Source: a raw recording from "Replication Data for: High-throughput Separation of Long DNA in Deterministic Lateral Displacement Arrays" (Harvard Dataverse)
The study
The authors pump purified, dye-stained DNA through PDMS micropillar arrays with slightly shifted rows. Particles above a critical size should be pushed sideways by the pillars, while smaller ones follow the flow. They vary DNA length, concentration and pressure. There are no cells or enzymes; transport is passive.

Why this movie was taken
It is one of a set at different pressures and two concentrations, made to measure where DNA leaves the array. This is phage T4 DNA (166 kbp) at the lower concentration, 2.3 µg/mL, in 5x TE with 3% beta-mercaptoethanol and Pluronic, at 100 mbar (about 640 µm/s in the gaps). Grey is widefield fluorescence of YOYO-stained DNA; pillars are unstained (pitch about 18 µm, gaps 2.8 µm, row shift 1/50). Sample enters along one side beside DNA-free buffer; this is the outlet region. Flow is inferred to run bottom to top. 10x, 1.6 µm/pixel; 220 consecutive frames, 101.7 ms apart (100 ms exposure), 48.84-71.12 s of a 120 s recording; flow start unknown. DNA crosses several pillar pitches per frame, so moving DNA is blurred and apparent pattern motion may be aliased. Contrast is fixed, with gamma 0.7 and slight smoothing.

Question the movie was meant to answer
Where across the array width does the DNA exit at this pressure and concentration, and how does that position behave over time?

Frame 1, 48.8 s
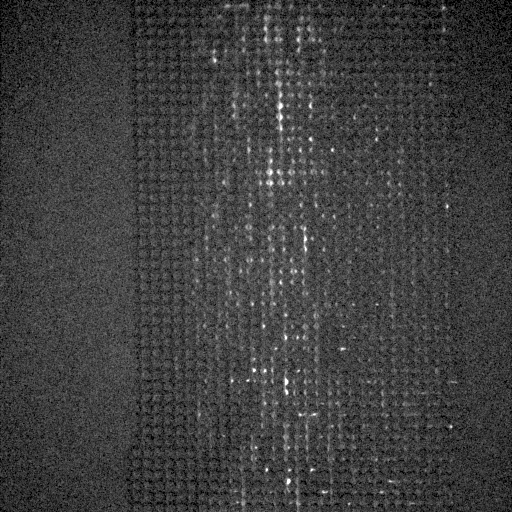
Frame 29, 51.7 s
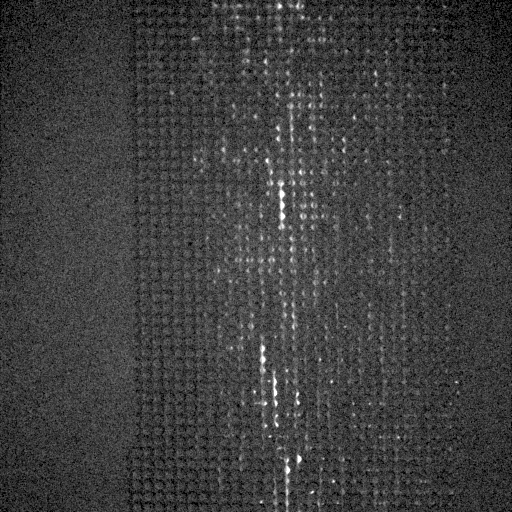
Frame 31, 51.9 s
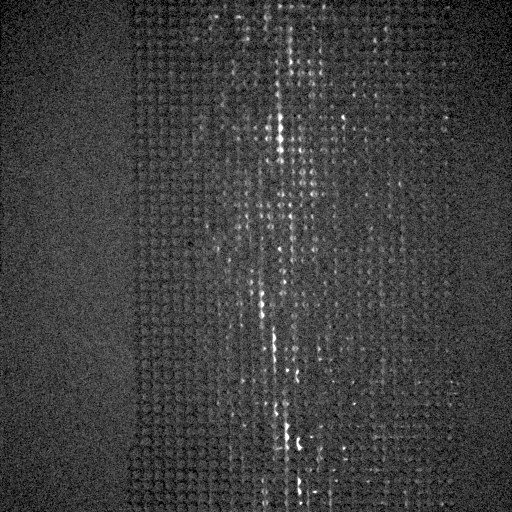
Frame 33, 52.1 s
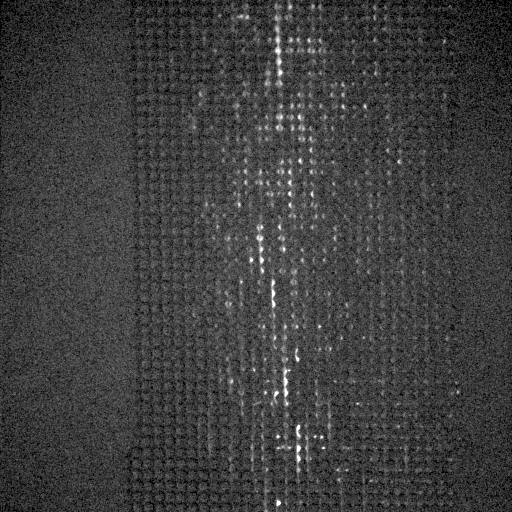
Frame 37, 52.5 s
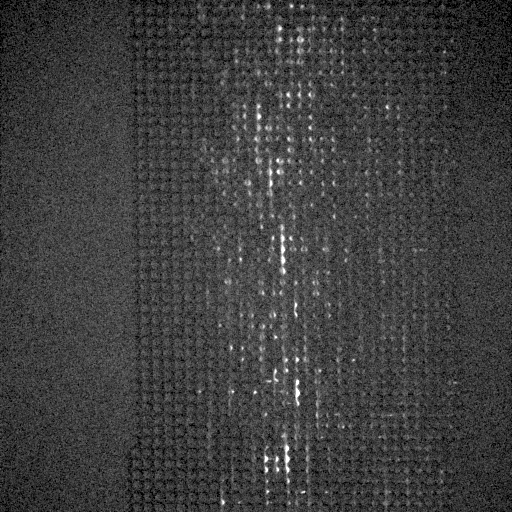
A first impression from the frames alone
The brightest DNA objects repeatedly use almost the same lane. Seen: long bright streaks recur along nearly the same slightly tilted line at about 48.8, 51.9, 54.9, 57.7, 60.2, 61.9, 63.4, 64.7, 67.9, 70.4 and 71.1 s, although the band is many channels wide. Denser DNA alone predicts more bright objects centrally, but perhaps not such narrow repetition. Inference: an upstream pillar or inlet-junction defect may gather DNA and shed clumps into one lane, or clumps may follow a different displacement path from single coils. Either would bias the brightness-weighted exit position toward clumps.

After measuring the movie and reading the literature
Bright DNA clumps favour one pillar lane
In one 22-second recording, 13 of the 26 brightest long DNA tracks, probably clumps, run in a single one of about 30 lanes and most others run close beside it, a narrower pattern than the dimmer DNA; this excess was not repeated at half the pressure, and its cause lies out of view.

The tests that would settle the cause are missing: the upstream array was not in view and there is no second recording at 100 mbar. The nearest comparison, at 50 mbar, did not repeat the excess. The claim is therefore about one movie.

In that movie the first reader was right. Lane 14 of 30 holds the brightest point in 10 of the 11 frames listed and 147 of 220 overall. Of 26 long bright tracks 13 run in it, split evenly between the film's halves; 12 run in lanes 12, 13 and 15 and one in lane 11. It is a favoured lane with neighbours. Dim DNA spreads far more widely.

A crowded lane could look bright by overlap. Summing other lanes to the same mean gives 1.8-4.7 times fewer samples above 0.2, though no deficit at the low threshold 0.1. The result survives other baselines and windows. Reversing time leaves 3 of 46 tracks, but one shuffle left 9, so a few tracks may be false. The pattern is in single frames, so averaging or shearing did not create it; a 22 s excerpt cannot show that the lane lasts longer.

Bright objects hold about four to six times the signal of faint peaks and move faster. I infer clumps or concatemers; their size was not measured. Of the 26 tracks 22 keep their lattice lane over a median of 33 rows, as displaced objects should, though the linker favours this.

Other movies limit the claim. At 50 mbar lane 14 is again the mean peak, but its bright tail equals density; lane 10 has a small excess. At 500 mbar lane 17 has a weak tail in badly aliased data. High-concentration bands look smooth.

Why lane 14 is untested. Large objects may share an effective displacement angle, or an upstream site may shed clumps into a lane that is then conserved. Lane 14 arrivals are somewhat regular at two lines (p about 0.01), but not at y=440 with longer minimum gaps, not consistently at other thresholds, and not at 50 mbar. I put shedding at 0.3.

The suspected bias of the mean exit position is about 0.2 of 30 lanes.

The paper plots outlet profiles, calls dilute streams stable and discusses 'super-molecules' only at high concentration. The nearest work I opened sorts microsphere clusters in such an array. What is left as new is modest: dilute DNA clumps concentrated in one lane, seen once.

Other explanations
1. Density and overlap of ordinary coils. Against at 100 mbar: 1.8-4.7 times too few samples above 0.2. For: fits lane 14 at 50 mbar. 0.1 at 100 mbar.
2. Size-dependent average displacement with no special site: large objects share one effective angle. For: lanes 12, 13 and 15 also carry bright objects; the favoured lane shifts at 500 mbar. Against: a mixed mode should broaden the lane; lane 14 is the mean peak at both 50 and 100 mbar. 0.45.
3. Upstream trap shedding clumps. For: same mean-peak lane at two pressures; lane 14 arrivals somewhat regular. With a 5-frame minimum gap and threshold 0.2, CV 0.36 and 0.35 against null 0.56 and 0.58, p 0.012 and 0.008 (y=300, 150). Against: at y=440 p is 0.066, with a 7-frame gap 0.17; at threshold 0.25 p ranges from below 0.001 to 0.50; post hoc; the same objects at each line; absent in lane 14 at 50 mbar (p 0.27-0.91); neighbours irregular. 0.3.
4. Optics or a brighter gap. Not tested directly; bright objects occur in several lanes and the lane differs at 500 mbar. 0.05.
5. Excerpt, averaging or display artefact. 0.02 for the pattern itself: it is in single frames, frame differences are uniform (18.6-19.1), saturation is 0.05% and the mean falls about 2%.
Remainder: unknown cause.

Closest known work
Nearest opened: PMC13118485 (opened, passages), same group: microspheres and their clusters routed by size in a displacement array, with intermediate outlets. Same: clusters displace differently from singles. Differs: hard spheres, reservoir counts, no single lane.
PMC9611613 (source, opened): same data; bright and dim objects not separated.
PMC10893274 (opened, passages): blob growth and shedding at stagnant zones, preferred paths in other pillar arrays. Differs: semi-dilute lambda DNA at 400 ug/mL, elastic instability.
PMC10603618 (opening of abstract only): viscoelastic DNA waves.
PMC11587867 (cited single-column bumping paper): not available, a check.
What is left as new: dilute T4 objects of highest brightness concentrated in one lane, in one movie.

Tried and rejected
Density and overlap: rejected for lane 14 at 100 mbar, accepted at 50 mbar. Slow dwell as the cause of brightness: rejected, brighter is faster. Baseline or window choice: does not change the result. Chance linking: 3 tracks when time is reversed against 46, though one shuffle gave 9. Strict periodicity: not claimed. Bias of the mean exit position: small; signal >0.15 is 12% at lane 13.79 and all signal is at 15.04, so removing it moves the centroid about 0.2 lane of 30 (calculated). Eight literature searches found no DNA clump lane; absence there is weak evidence. Correction to my first draft: it said five searches, and 'two to five times' is now 1.8-4.7.

